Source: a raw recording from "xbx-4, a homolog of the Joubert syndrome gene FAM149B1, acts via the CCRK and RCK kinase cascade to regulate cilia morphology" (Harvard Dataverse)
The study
The authors study XBX-4, the worm homolog of the Joubert syndrome protein FAM149B1, in sensory cilia. They filmed GFP-tagged XBX-4 in live wild-type worms and dyf-18 mutants (DYF-18 is the worm CCRK kinase), in AWA, amphid and phasmid cilia, to make kymographs and measure particle velocities.

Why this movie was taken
It is one of several wild-type AWA recordings in that collection. The deposit includes recordings used for kymographs and others filed as not moving or discarded; which group this one belongs to is not stated. It shows the head at the cilia of the AWA olfactory neuron. Grey is XBX-4::GFP from a gpa-4-derived AWA promoter (promoter and tag order inferred from the file name); dendrites and autofluorescence may also appear. Single plane, one channel (488 nm), 512 x 512 px, 0.133 µm per pixel, 313 frames 0.301 s apart (0 to 93.8 s). No stimulus is recorded; age, immobilisation and orientation are unknown. Light smoothing, fixed contrast with gamma 0.51 (bright spots may clip), no bleach correction. The stack was probably motion-aligned, so shifting black edges and whole-image jumps or rotations can be artefacts.

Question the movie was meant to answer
How is XBX-4::GFP distributed in wild-type AWA cilia, and does any of it move along them over time; if so, in which direction and how fast?

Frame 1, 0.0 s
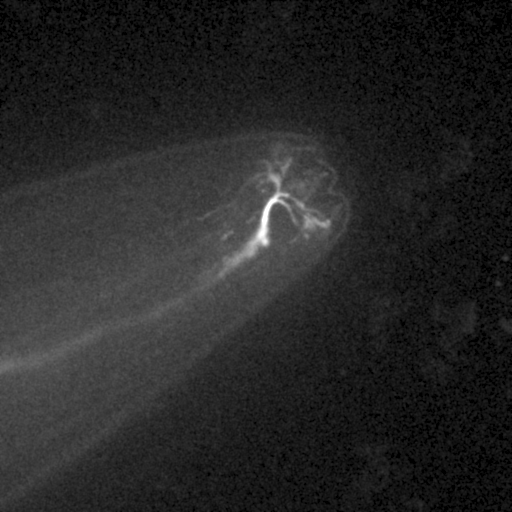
The AWA olfactory neuron sends a dendrite to the nose, where it ends in a cilium whose branches fan out beneath the cuticle and carry odorant receptors, including ODR-10 for diacetyl. Cilia make no protein of their own, so their components must come through the dendrite and the ciliary base. In other worm cilia, kinesin-II and OSM-3 motors carry IFT trains outward along microtubules and dynein brings them back. The experiment asks whether XBX-4 also travels along the cilium, as part of such trains or otherwise, or stays put or diffuses.

At the start, XBX-4::GFP is already strongly enriched in the cilium. The dendrite is only a faint strand, brightening into a broad, diffuse region at its tip, probably the periciliary compartment, with a compact bright knob where the cilium appears to begin. The signal peaks in the curved trunk, which runs about 6 to 7 µm before splitting. XBX-4 also reaches the branches, more weakly and unevenly, with a brighter patch toward the nose tip. Thin branches hold less protein and may leave the focal plane, so their dimness need not mean exclusion. The near-continuous trunk signal suggests a large resident or diffusing pool that could mask moving particles; one frame cannot show transport.

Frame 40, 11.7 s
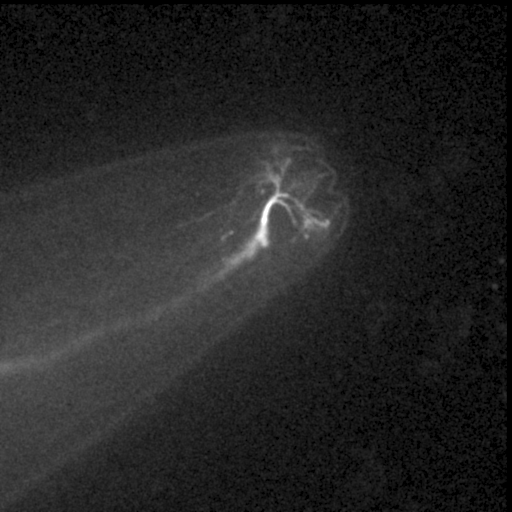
The AWA cilium is already moving XBX-4 outward along its trunk. From about 4 to 9 s a faint brightening travels through the outer half of the trunk toward the fork at about 0.7 µm/s, following the curve of the cilium. In other worm cilia, IFT dynein subunits ride outward through middle segments at 0.75 to 0.79 µm/s (PMC3112216), so XBX-4 probably travels with IFT trains here too. The moving fraction is only a few percent above the standing signal, so most XBX-4 is resident, diffusing or clipped from view in the brightest part of the trunk. No matching inward movement stands out.

The overall distribution holds: the trunk stays brightest, the base and periciliary region remain filled, and the nose-tip patch keeps its place. All of them dim by roughly a tenth without a gain elsewhere, which fits bleaching, perhaps with slight defocus, better than export.

The thin process running back from the fan is labelled along the same path at the start and end of this interval, as is the one crossing the fan. XBX-4 therefore occupies very thin distal processes that neither grow nor retract here.

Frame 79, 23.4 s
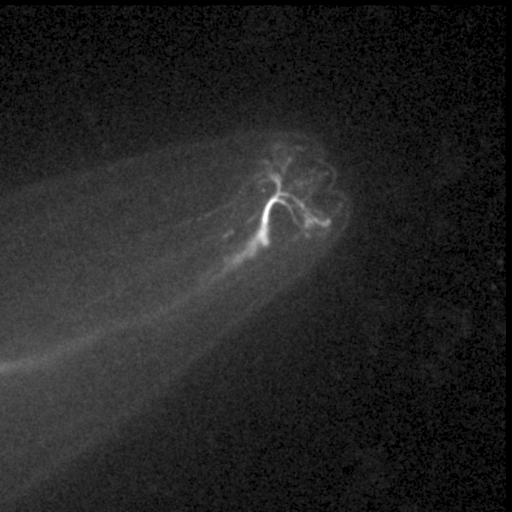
The AWA cilium continues to send a small part of its XBX-4 outward. A faint track runs through the outer trunk from about 12 to 16 s at about 0.8 µm/s, close to the speed of the one before, while no inward track rises above the noise. The bright standing pool, still clipped in places, leaves little contrast for moving material, so quieter stretches need not mean that transport stops.

The distribution itself keeps its order: the trunk is richest, the base and periciliary region stay filled, and the nose-tip patch persists. The trunk near its base has dimmed by about a fifth since the start, and its part nearer the fork by only about a tenth. Bleaching explains most of the loss; the difference could come from a slight tilt in focus or from XBX-4 carried outward.

The fine branches keep their paths. The spur beside the trunk begins to emerge, while the upper branches weaken slowly, which together favour a gradual focal change over growth or retraction. The rearward process stays continuous, so its beaded look in a single view is probably noise rather than discrete XBX-4 clusters.

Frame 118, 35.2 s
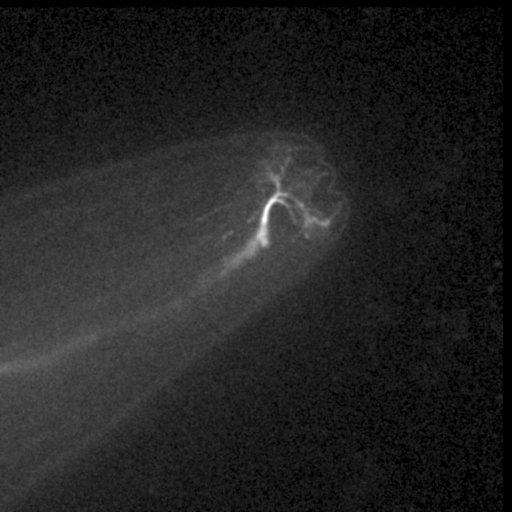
Outward XBX-4 transport is now clear in the AWA trunk. A bright pulse leaves the middle of the trunk at about 24 s and reaches the fork by about 28 s, at about 0.75 µm/s, and another follows between about 28 and 34 s at about 0.6 µm/s. Such speeds in other worm cilia are those of kinesin-II and OSM-3 sharing a train, between about 0.5 µm/s for kinesin-II alone and 1.2 µm/s for OSM-3 alone (PMC3112216), so XBX-4 is probably cargo of IFT trains or bound to them. No inward track is distinct from noise, and the pulses cannot be followed into the thin branches.

The pulses ride on a much larger standing pool. The trunk remains richest, the base and periciliary region stay filled, and the nose-tip patch neither spreads nor moves along its branch. Gradual dimming without a lasting gain elsewhere again fits bleaching, perhaps with defocus, better than export.

The spur beside the trunk sharpens while the upper branches and the part of the rearward process nearest the fan slowly lose contrast. These opposite, gradual changes suggest a small focal tilt rather than branch growth or XBX-4 delivery.

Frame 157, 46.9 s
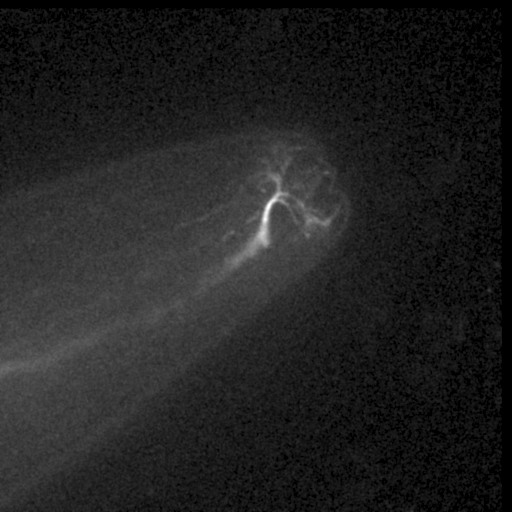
The AWA trunk keeps carrying XBX-4 outward. Overlapping tracks cross the outer trunk between about 37 and 44 s, most at about 0.7 µm/s and some perhaps slower. A possible fast inward movement near 43 s is too close to noise to count, so return transport remains unseen rather than excluded.

The standing pool remains far larger than the moving part. The trunk is richest, the base, periciliary region and nose-tip patch stay filled, and all dim without a matching gain. The half of the trunk nearer the fork has lost less signal than the half nearer the base. This may be a tilt in focus, or outward delivery partly offsetting the bleaching.

Two small XBX-4 spots, one behind the fork and one near the front of the fan, become most distinct at about 42 to 45 s. Both were present earlier at the same places, and trains at the trunk's speed would have moved 3 to 5 µm within 6 s. They are therefore probably anchored XBX-4 or thin branches seen nearly end-on, and their brightening together suggests refocusing. The rearward process keeps the path and length it had before.

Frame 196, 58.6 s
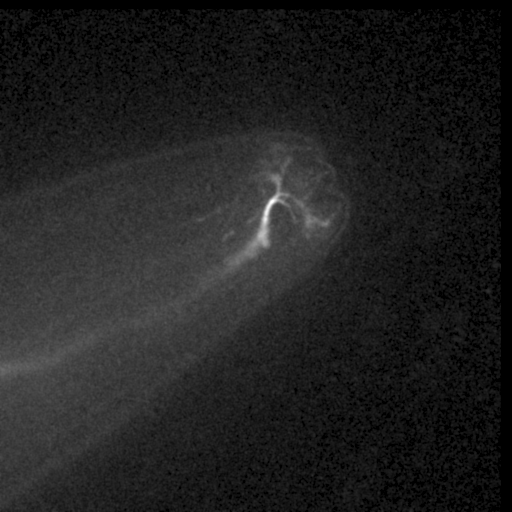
XBX-4 moves outward along the AWA trunk in the clearest pulse so far, leaving the middle of the trunk at about 55 s and nearing the fork by about 59 s at about 0.75 µm/s. A weaker track precedes it from about 49 s at about 0.7 µm/s. Similar speeds in successive pulses, with no inward counterpart above the noise, argue for motor-driven traffic rather than diffusion. As the standing signal fades and no longer clips, a moving fraction of only about 5% becomes easier to see.

The larger pool stays in place: the trunk is still richest, the base and periciliary region stay filled, and the nose-tip patch holds its position. All have dimmed further, with no compensating gain, so bleaching remains the main explanation.

The two spots noted earlier persist where they were, though both are less distinct than at their peak, so they remain compatible with anchored XBX-4 or branches seen end-on. The rearward process is weak in any one view but remains labelled along its full path, so it has not shortened. No XBX-4 particle can be followed in these thin processes.

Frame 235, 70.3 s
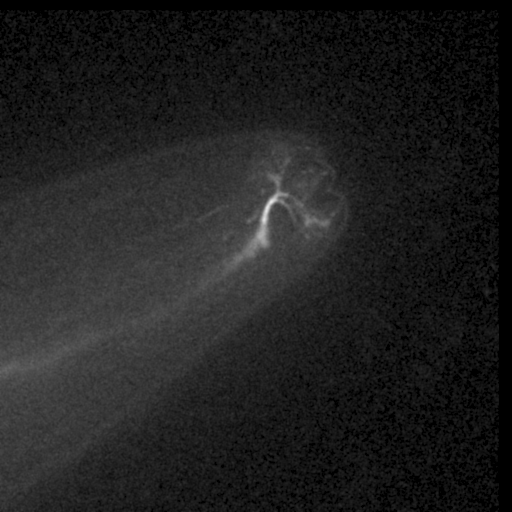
The AWA trunk continues to carry XBX-4 outward. A pulse already under way reaches the fork by about 62 s at about 0.6 µm/s, and another crosses the outer trunk from about 61 to 66 s at about 0.65 µm/s. Inward movement is again not distinguishable from noise.

These pulses do not visibly reshape the pool. XBX-4 remains in the trunk, base and nose-tip patch, and the continued dimming, to roughly half of the starting signal near the base, fits bleaching, perhaps with defocus. The half of the trunk nearer the fork stays relatively brighter.

The spur beside the trunk remains distinct, while the short segment behind the cilium base loses contrast from about 64 s and the upper branches keep weakening. Gradual changes in opposite directions suggest focal tilt. The rearward process and the one crossing the fan keep their paths, so the branches themselves persist.

Small spots among the upper front branches become more distinct from about 64 s, but none follows a traceable path. They could be branches seen end-on or local XBX-4 clusters, and they give no transport direction or speed.

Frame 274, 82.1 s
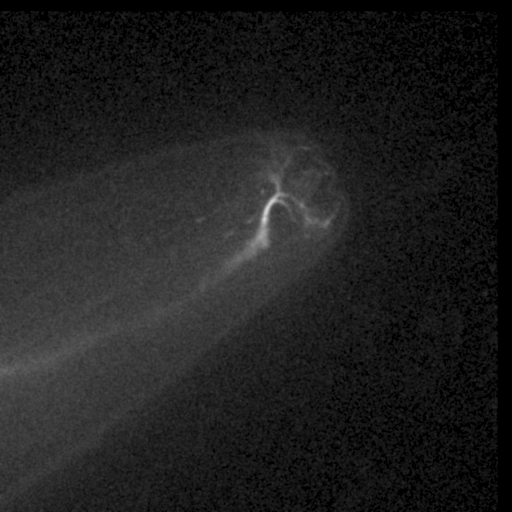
Outward XBX-4 transport is only just detectable in the AWA trunk over this interval. A faint track crosses the outer trunk at about 70 to 74 s, at roughly 0.8 to 1 µm/s, and weaker ones may follow after about 76 s. The signal has fallen to about half, so noise hides trains more easily, and the weaker tracks need not mean that traffic has slowed.

The cilium still holds most of its visible XBX-4 in the trunk, base and periciliary region. The nose-tip patch dims along with them, its two ends by a similar amount, so nothing suggests movement of XBX-4 across it. The trunk near the fork remains brighter than the part near the base.

The rearward process looks broken in single views but is still labelled along its path, and the segment behind the base stays weak. The spur beside the trunk loses contrast after about 77 s. Small spots among the upper front branches, the one behind the fork and a brighter point on the forward branch all occupy places where signal was seen before. They are fixed structures that vary in clarity, and they give no direction or speed.

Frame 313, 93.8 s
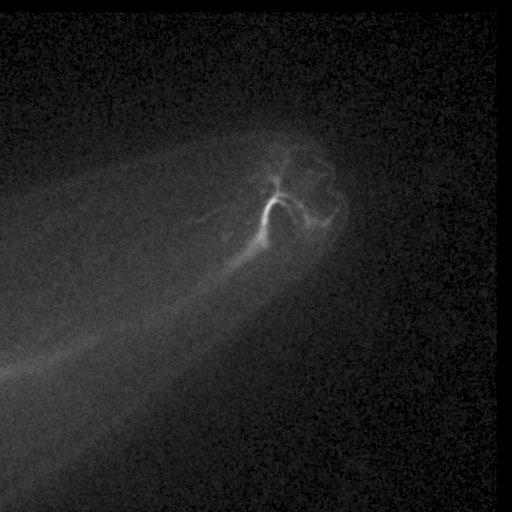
The AWA cilium ends the recording with XBX-4 in the same compartments: the trunk is richest, the base and periciliary region stay filled, and the nose-tip patch persists. Within the trunk, however, the balance has shifted. The half nearer the fork is now well over 1.5 times as bright as the half nearer the base, whereas both were similarly bright, and partly clipped, at the start. Outward transport may help to supply the outer trunk, but uneven focus could produce the same gradient.

No outward or inward track is distinguishable from noise in these last 12 s. With the signal reduced to about half or less, this limits detection and does not show that the earlier outward traffic has stopped.

The nose-tip patch does not strengthen, and the point on the forward branch becomes less distinct in place, so neither suggests delivery. The rearward process stays labelled along its full path while the trunk spur fades. The thin, wavy strand in front of the fan continues into the outline of the head, so it is probably the surface of the lips rather than an XBX-4-filled branch.

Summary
The AWA neuron must supply its cilium through the dendrite and ciliary base. In other worm cilia, kinesin-II and OSM-3 carry IFT trains outward and dynein returns them. At 0 s, XBX-4::GFP is already strongly enriched in the cilium: the dendrite is faint, the probable periciliary region is brighter and the trunk is brightest, partly clipped. XBX-4 also enters the thin branches, with a local patch near the nose tip.

A small part of this XBX-4 moves. Faint pulses travel outward through the outer half of the trunk at about 0.7 µm/s, clearest at about 4 to 9, 24 to 28 and 55 to 59 s. The large standing pool keeps its compartments to 93.8 s while most regions dim by about half with no matching gain elsewhere, so bleaching, perhaps with defocus, is likelier than export. The trunk near the fork dims least. The fine branches keep their paths throughout; the upper ones lose contrast steadily and the spur beside the trunk sharpens and then fades, which focal tilt explains better than growth or delivery.

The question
The movie answers most of the question. XBX-4 is richest in the trunk, fills the base and periciliary region, and reaches the branches more weakly. Some of it moves outward along the outer trunk at about 0.68 µm/s (range of uncertainty 0.58 to 0.74). This is close to the 0.75 to 0.79 µm/s of IFT dynein subunits in the middle segments of other worm cilia (PMC3112216), so XBX-4 probably travels with IFT trains, although no IFT marker is present to prove it. Tracks are weak after 70 s and lost in noise after 82 s. Inward movement is not resolved and not excluded. No movement could be followed in the branches or dendrite; regular trains about 10% above the standing signal should have been visible in the first few micrometres of the branches, but weaker ones could be missed.

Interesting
1. XBX-4 pulses move at a speed between those of kinesin-II alone (about 0.5 µm/s) and OSM-3 alone (about 1.2 µm/s; PMC3112216), as if both motors share the load. Confidence in the outward movement is high, in the motors low. Co-imaging XBX-4 with an IFT protein, and repeating this in kap-1 and osm-3 mutants, would test it. A dyf-18 recording from the same collection also shows XBX-4 tracks at about 0.7 µm/s, so in that animal transport does not require DYF-18.

2. The trunk near the fork keeps its signal better than the trunk near the base. Outward delivery could replace bleached XBX-4 there, but tilt in focus and early clipping limit confidence to low. FRAP of each half, with z-stacks and endogenously tagged XBX-4, would test it.

3. XBX-4 reaches very thin processes, including a long rearward one, and a persistent patch near the nose tip. I am confident of the signal, less so that every strand belongs to AWA, and the wavy line in front of the fan is probably the lip surface. An AWA membrane marker and a tubulin marker would show which strands are branches and whether the patch is a local concentration or overlapping branches.

